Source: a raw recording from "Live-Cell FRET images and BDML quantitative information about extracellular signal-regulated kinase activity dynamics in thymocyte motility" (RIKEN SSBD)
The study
The authors use two-photon time-lapse imaging of T-lineage cells carrying a nuclear ERK FRET biosensor (Lck-EKAREV-NLS mice) in lymph node, explanted thymus and thymic slices. In overlay experiments, sorted thymocytes, with or without a MEK inhibitor, are seeded onto unlabelled C57BL/6 thymic slices.

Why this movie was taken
It is one of several recordings comparing the motility of inhibitor-treated and control thymocytes; controls were filmed on other dates. Here CD4 single-positive cells had U0126 (10 µM, 15 min) before seeding and were imaged within 5 h. Region: medulla according to the paper, though the archive title says cortex. Green is CFP + FRET, magenta red-channel autofluorescence, blue probably collagen second harmonic (identities inferred). Labelled cells are few, possibly dim, smooth green discs about 5-7 µm across; most signal is inferred to be host autofluorescence: white or magenta bodies (dendritic cells according to the paper) and green specks or granular clusters. Colour and brightness do not report ERK activity. Maximum projection of 10 planes 3 µm apart, so cells can enter or leave in depth; drift is uncorrected. Field 170 µm; 40 frames, about 33.1 s apart, 0 to 21.5 min.

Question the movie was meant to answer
How, if at all, do CD4 single-positive thymocytes move within the slice after MEK inhibitor pretreatment?

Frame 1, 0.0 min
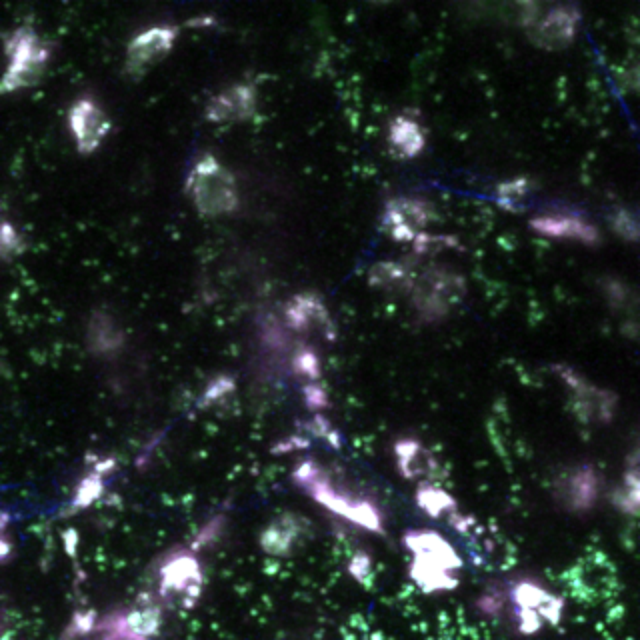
This is thymic medulla, where CD4 single-positive thymocytes complete selection before export. In other work, these cells crawl by actomyosin-driven amoeboid motility, their rapid movement depends partly on CCR7 (PMC10325719), and they pause on dendritic and epithelial cells to test their receptors against self-peptides. Receptor engagement activates Ras, Raf, MEK and ERK. U0126 blocks MEK1/2, so the experiment asks whether thymocytes deprived of ERK activation still move, and whether they roam or stall. Inhibition may have partly worn off since the 15 min pulse, and this movie has no control of its own.

At the start, the host stroma dominates. Large, irregular autofluorescent cells, some drawn out with processes, are probably dendritic cells or macrophages loaded with granules; several lie along thin strands of probable collagen, perhaps a perivascular framework. The scattered specks and granular clusters are too small or coarse to be labelled nuclei and probably mark host vesicles. The dark spaces between are presumably packed with unlabelled resident thymocytes.

The rounded body below the bright elongated stromal cell is about 11 µm across and granular, with one brighter lobe, so it is more likely a host phagocyte than a labelled nucleus. Better candidates for seeded cells are far fainter: smooth patches about 5 µm across with CFP/FRET signal and little red autofluorescence, among the granules near the upper edge. One frame cannot show whether they move.

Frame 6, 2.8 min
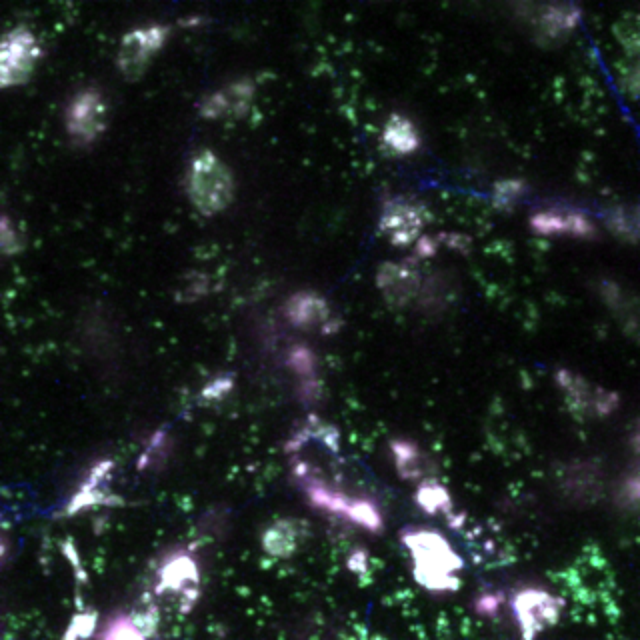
A few very faint smooth discs, probably seeded thymocytes, change place between frames while the stroma holds still. One about 5-7 µm across, near the drawn-out process of an elongated stromal cell by the upper edge, shifts 4-5 µm per frame from 1.1 to 2.8 minutes, about 7 µm/min, and turns back, as a crawling cell scanning its surroundings would. By 2.8 minutes two more lie side by side in the dark parenchyma beside the curved collagen strand. These cells carry CFP/FRET signal with little red autofluorescence, unlike the granular host cells. They are barely above background, so identity is probable rather than certain, but at least some treated cells seem able to move. Nothing here reports how far MEK is inhibited.

The granular rounded body below the elongated stromal cell shifts no more than its anchored neighbours, and its inclusions fit a host phagocyte.

The stromal cells largely hold their positions, as expected of an anchored network. Processes of the cells along the lower collagen strand become more distinct, possibly through slow probing. However, the central bead-like bodies and several others dim while the upper strand strengthens, so a shift in sampled depth could explain much of this.

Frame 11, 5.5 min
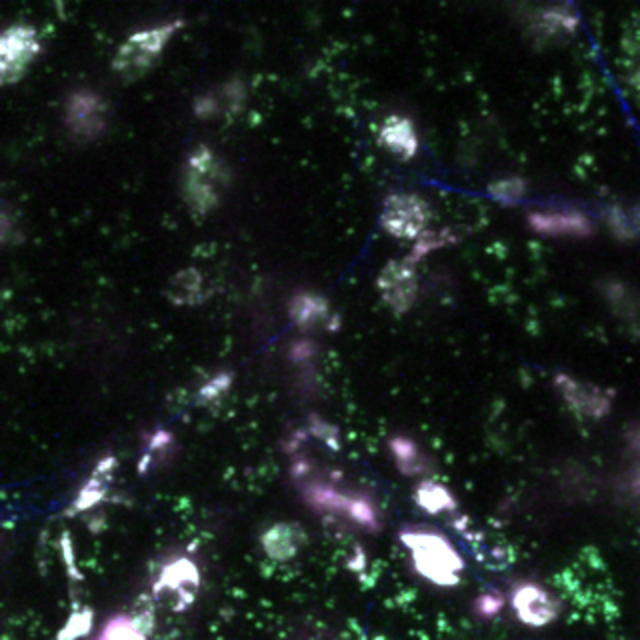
Two faint smooth discs, probably seeded thymocytes, crawl through the dark parenchyma beside the curved collagen strand. They start side by side at 2.8 minutes and move the same way in the next frame; one then keeps going while the other turns and heads off at a steep angle. Taken as two continuous paths to 4.4 minutes, their steps are about 11-20 and 12-15 µm/min, brisk amoeboid crawling with a turn rather than a stall. Each disc is about 4-7 µm across and adds CFP/FRET signal with little red, unlike host granules. Because they are so faint and the frames are 33 s apart, the pairing between frames could be wrong, and both fade from view by about 5 minutes, probably by leaving the sampled depth. The granular rounded body stays in place and looks like a settled host phagocyte.

The stroma stays anchored, but some cells may be remodelling. Between the two round granular cells below the upper collagen strand, a beaded fragment becomes a drawn-out, branched process by about 3.9 minutes and persists, perhaps a dendritic cell or macrophage extending along its neighbours. The bright cell near the dense granular cluster resolves into a ring around a dark centre, which could be its nucleus or a phagosome. Meanwhile the elongated stromal cell blurs and new collagen segments appear, so a depth shift could explain both changes.

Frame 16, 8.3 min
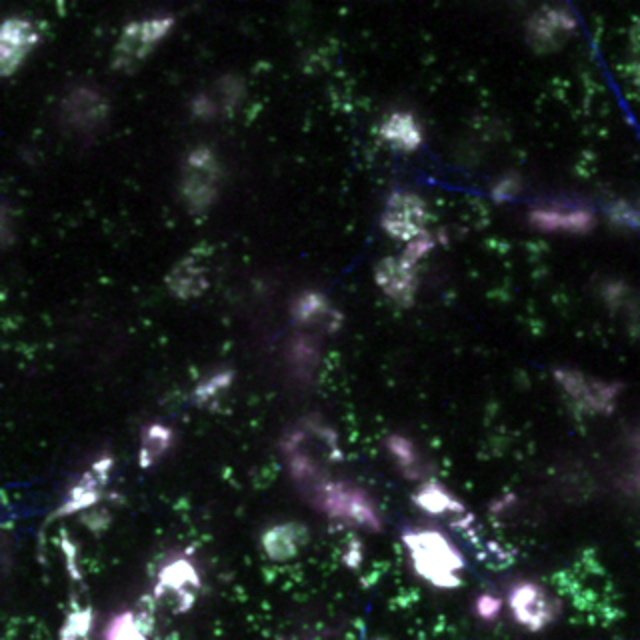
Another faint smooth disc, probably a seeded thymocyte, crawls past a granular host cell on the side of the tissue away from the stacked round cells. It appears at about 6.1 minutes above the host cell and by 8.3 minutes lies beyond its far side, skirting the granules without visibly lingering. If the same cell is seen in each frame, its steps are about 8-20 µm/min; two of these positions are crowded by specks, so the fastest step is uncertain. The disc is about 5-6 µm across where clear of the specks and has little red signal, unlike the host cell it passes. Such movement argues that treatment has not stopped all CD4 cells, though whether MEK is still blocked cannot be seen. The granular rounded body stays anchored, as a host phagocyte would.

The stromal cells remain anchored while their outlines change. The branched process between the two round granular cells shortens over this interval into a compact body between them, leaving a faint fragment beside it. A dendritic cell or macrophage may have probed and withdrawn, although its tip could have left the sampled depth. Along the lower collagen strand, a compact bright cell gradually resolves into a ring around a dark centre, perhaps its nucleus or a vacuole. Nearby granular cells sharpen while others fade, so a depth shift could contribute here too.

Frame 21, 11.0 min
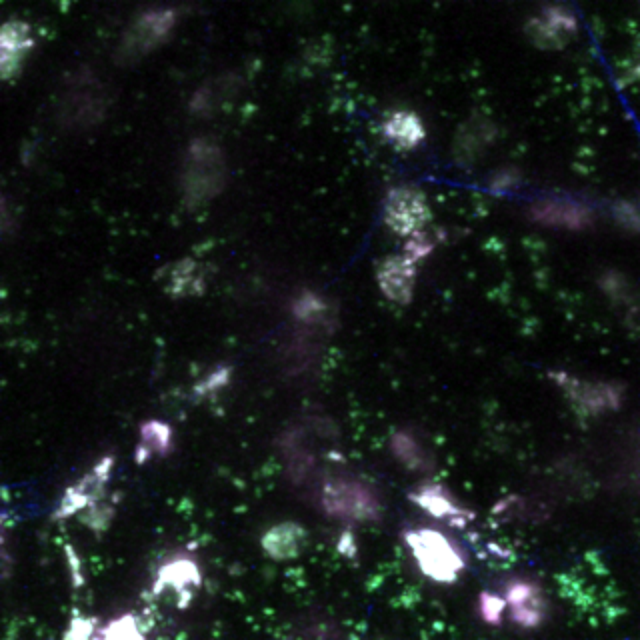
The faint disc that skirted the granular host cell moves on, with steps of about 12 and then 8 µm/min, until 9.4 minutes, and is gone in the next frame, probably out of the sampled depth. Other smooth, mainly CFP/FRET patches, about 7-8 µm across, appear for single frames, one in the central dark parenchyma at 9.4 minutes and one by the upper collagen strand at 10.5. Brief appearances like these fit thymocytes crossing the imaged layer, but a single sighting gives no speed. The granular rounded body keeps its place and its mottled interior, as a host phagocyte would.

A dim rounded body gradually emerges beside the upper collagen strand, but it is about 11 µm wide and brightens without travelling. It is probably another host cell coming into the sampled depth, since several elongated stromal cells fade over the same minutes.

Some anchored cells do seem to rearrange internally. Beside the dense granular cluster, the ring-shaped cell becomes two-lobed and its small bright neighbour enlarges until they nearly touch, perhaps through shifting phagosomes or a cell-cell contact. Along the lower strand, another ring's dark centre fills in. Depth change could contribute to both, and neither reports on MEK inhibition.

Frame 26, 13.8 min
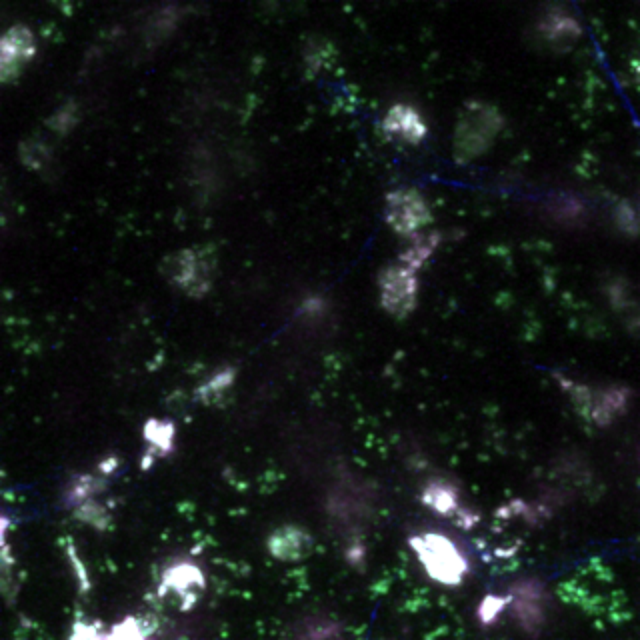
Faint smooth discs, probably seeded thymocytes, are still crawling. One about 5 µm across, below a granular host cell near the edge of the field, shifts at about 8 and then 12 µm/min from 11.0 to 12.1 minutes. Another runs briefly along the curved collagen strand at about 11 µm/min from 12.7 to 13.2 minutes, among specks that make its outline less certain. Both add CFP/FRET signal with little red. These short runs fit motile cells passing through the layer rather than a general arrest, although none is followed long enough to tell roaming from confined scanning.

The rounded body beside the upper collagen strand becomes clear in place and now spans well over 10 µm, too large for a labelled nucleus.

Several diffuse stromal cells fade while other bodies strengthen, so the sampled depth is probably still shifting. Against that background, the compact body between the two round granular cells draws out again into an oblique process by about 12 minutes and stays elongated, consistent with renewed probing by a dendritic cell or macrophage. In the dense granular cluster, the granules still surround a dark oval, probably the unlabelled nucleus of a single vesicle-loaded host cell. Nearby, the two-lobed cell blurs while its small neighbour remains bright and tapers toward it; contact remains uncertain.

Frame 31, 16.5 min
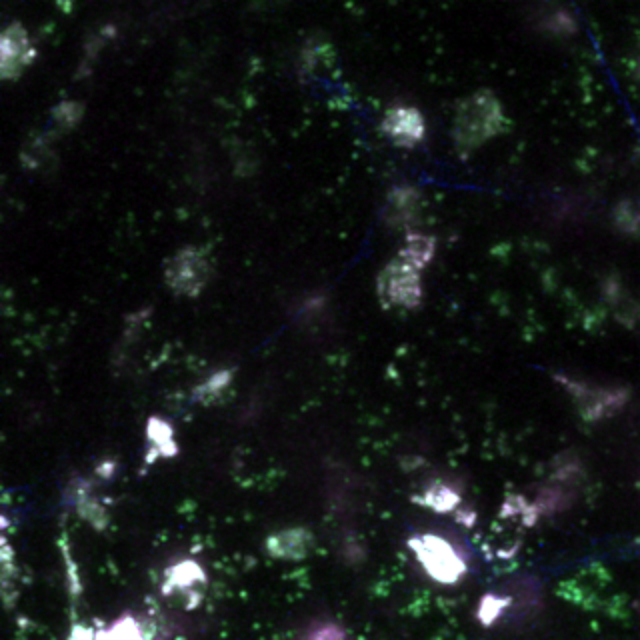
Fewer faint discs are visible now, but at least one probable seeded thymocyte still seems to move fast. A smooth disc about 5 µm across lies beside the curved collagen strand at 14.3 minutes, and one of similar size and weak red signal lies 12-13 µm farther along the strand in the next frame. If they are one cell it moved at over 20 µm/min; two cells in turn are also possible. A slower shift of about 12 µm/min near the upper stroma, from 15.4 to 16.0 minutes, is less certain. Nothing visible in this interval indicates a treated cell arrested on a host cell. The granular rounded body stays put and flattens slightly.

The host cells also change shape. On the lower collagen strand, a bright anchored cell rearranges: by about 15 minutes an extra lobe stands out on its lower side, and its beaded tail then reaches a few micrometres farther. This is probably a macrophage or dendritic cell moving loaded vesicles or extending a process. Nearby, a thin process gradually becomes traceable nearly down to the bright cell mass below it, through growth or tilt into the sampled depth.

The oblique process between the two round granular cells shortens again into a hollow-looking body against the lower one, consistent with repeated probing. The upper cell fades throughout, so depth shift remains a rival explanation. The body beside the upper collagen strand now shows granules and an angular edge, which strengthens its host identity.

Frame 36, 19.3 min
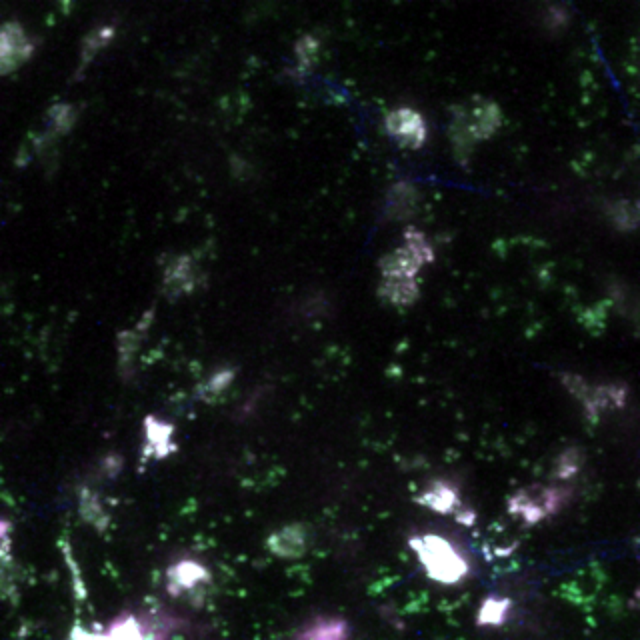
No probable thymocyte can be followed through this interval; only isolated faint patches appear, with none resolved in some frames. The whole field has dimmed since the start, so seeded cells may have left the sampled depth or fallen below detection, and their absence should not be read as a loss of motility. The granular rounded body keeps its place, as a host cell would.

The anchored host cells continue to rearrange. On the lower collagen strand, the bright cell puts up a small knob on its upper side by about 17.6 minutes and keeps it, becoming angular while its beaded tail persists. This fits a macrophage or dendritic cell redistributing vesicles or extending a short protrusion without moving its body. Between the two round granular cells, the hollow-looking body loses its cavity and by 17.6 minutes forms one continuous granular outline with the lower cell. The upper part remains richer in red autofluorescence, so close apposition of two cells is as likely as one cell changing shape.

Depth shift still competes: a round granular cell blurs as the elongated cell below it sharpens, and the ring-shaped cell near the lower edge loses its lower rim.

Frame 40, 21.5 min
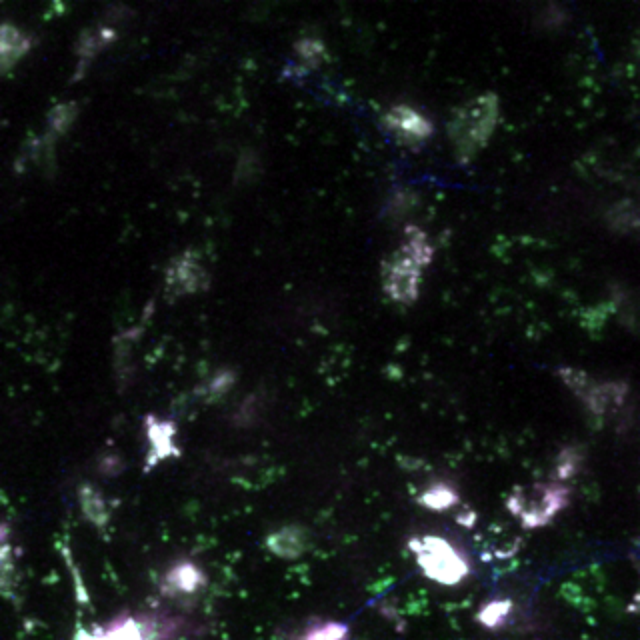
Faint smooth discs, probably seeded thymocytes, are crawling again as the movie ends. One about 6-7 µm across crosses the parenchyma beyond the upper strand, by way of steps near 18 and 15 µm/min, from 19.3 to 20.4 minutes. A second, 8 µm wide, moves down past the granular cell toward the bright strand cell at about 15 µm/min from 20.4 to 21.5 minutes. The pairing between frames is not certain, but both carry CFP/FRET signal with much less red than the host cells. Late motility makes general arrest unlikely, though MEK inhibition may have worn off. A further smooth patch between the bright strand cell and the granular rounded body forms where a granular cluster had been and dims without travelling, so it is probably vesicles leaving focus.

The anchored host cells keep reshaping. On the lower collagen strand, the bright cell's isolated lower bead joins its body by about 20.9 minutes and becomes a pointed corner, while its tail thickens, consistent with a macrophage or dendritic cell extending short, vesicle-loaded protrusions. The stacked granular bodies stay joined, but a notch and the redder upper part persist, so one cell changing shape and two cells in contact both remain possible. The bright round cell beside the upper strand flattens obliquely, though strands fading and appearing nearby keep depth shift possible.

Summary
In the thymic medulla, CD4 single-positive cells normally crawl by actomyosin-driven amoeboid motility, helped by CCR7 (PMC10325719), and pause on antigen-presenting cells; receptor engagement there activates MEK and ERK. Most of the signal here is host: anchored, vesicle-loaded cells, probably macrophages or dendritic cells, some along thin collagen strands. Between them, very faint smooth discs, mostly about 4-8 µm across with CFP/FRET signal and little red, shift from frame to frame. They are probably the seeded thymocytes. Two crawl side by side and part at 2.8 to 4.4 min, one skirts a granular host cell at 6.1 to 9.4 min, and others run at 11.0 to 13.2 and 19.3 to 21.5 min. The granular body of about 11 µm that stays put is more likely a host phagocyte.

The host cells hold position while changing shape. A cell on the lower strand is compact at 11 min, lobed by 16.5 and angular with short points at 21.5. Between two round granular cells, a process is drawn out at 5.5 min, compact at 8.3, hollow-looking at 16.5 and joined to the lower cell at 21.5. Some cells fade as others appear, so shifting depth probably explains part of this.

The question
Probably yes, some still move. Short paths step at roughly 7-20 µm/min, with turns, and frame-to-frame links of 4-10 µm are about three times as common as when frame order is shuffled. So this movie argues against a complete stop after U0126. Confidence is moderate: the discs are barely above background, paths last only two to seven frames, wrong pairings are possible, and fast cells stand out more than slow ones. A mean speed or arrested fraction cannot be given, and without a matched control the movie cannot say whether the inhibitor slows or speeds them. Nor does it show that MEK was still inhibited. Another treated recording also shows a faint disc crawling, about 14 µm in 2.2 min.

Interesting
1. Two discs travel together for one frame and then part (2.8 to 4.4 min). Each may follow its own scanning path, with no shared track holding them. Confidence is low to moderate. Brighter membrane label, frames every 10 s and z-stacks, in paired treated and control cells of different label on one slice, would test this and the drug effect.

2. The lower-strand cell extends short points without moving its body (11 to 21.5 min). It could be a resident phagocyte sampling its surroundings. The shape change is fairly secure, though identity and cause are not. Single-plane stacks in CD11c or macrophage reporter slices would test this.

3. Some granules, including those around a dark oval, probably a nucleus, seen from the start, emit mainly in the CFP/FRET range, whereas other bodies also emit strongly in the red channel. Host cells may store chemically different material, such as lipofuscin in the broad-spectrum bodies. The spectral difference is clear, but the chemistry is a guess. Spectral or lifetime imaging of unseeded slices, followed by staining for lysosomes and for macrophage and epithelial markers, would test it.

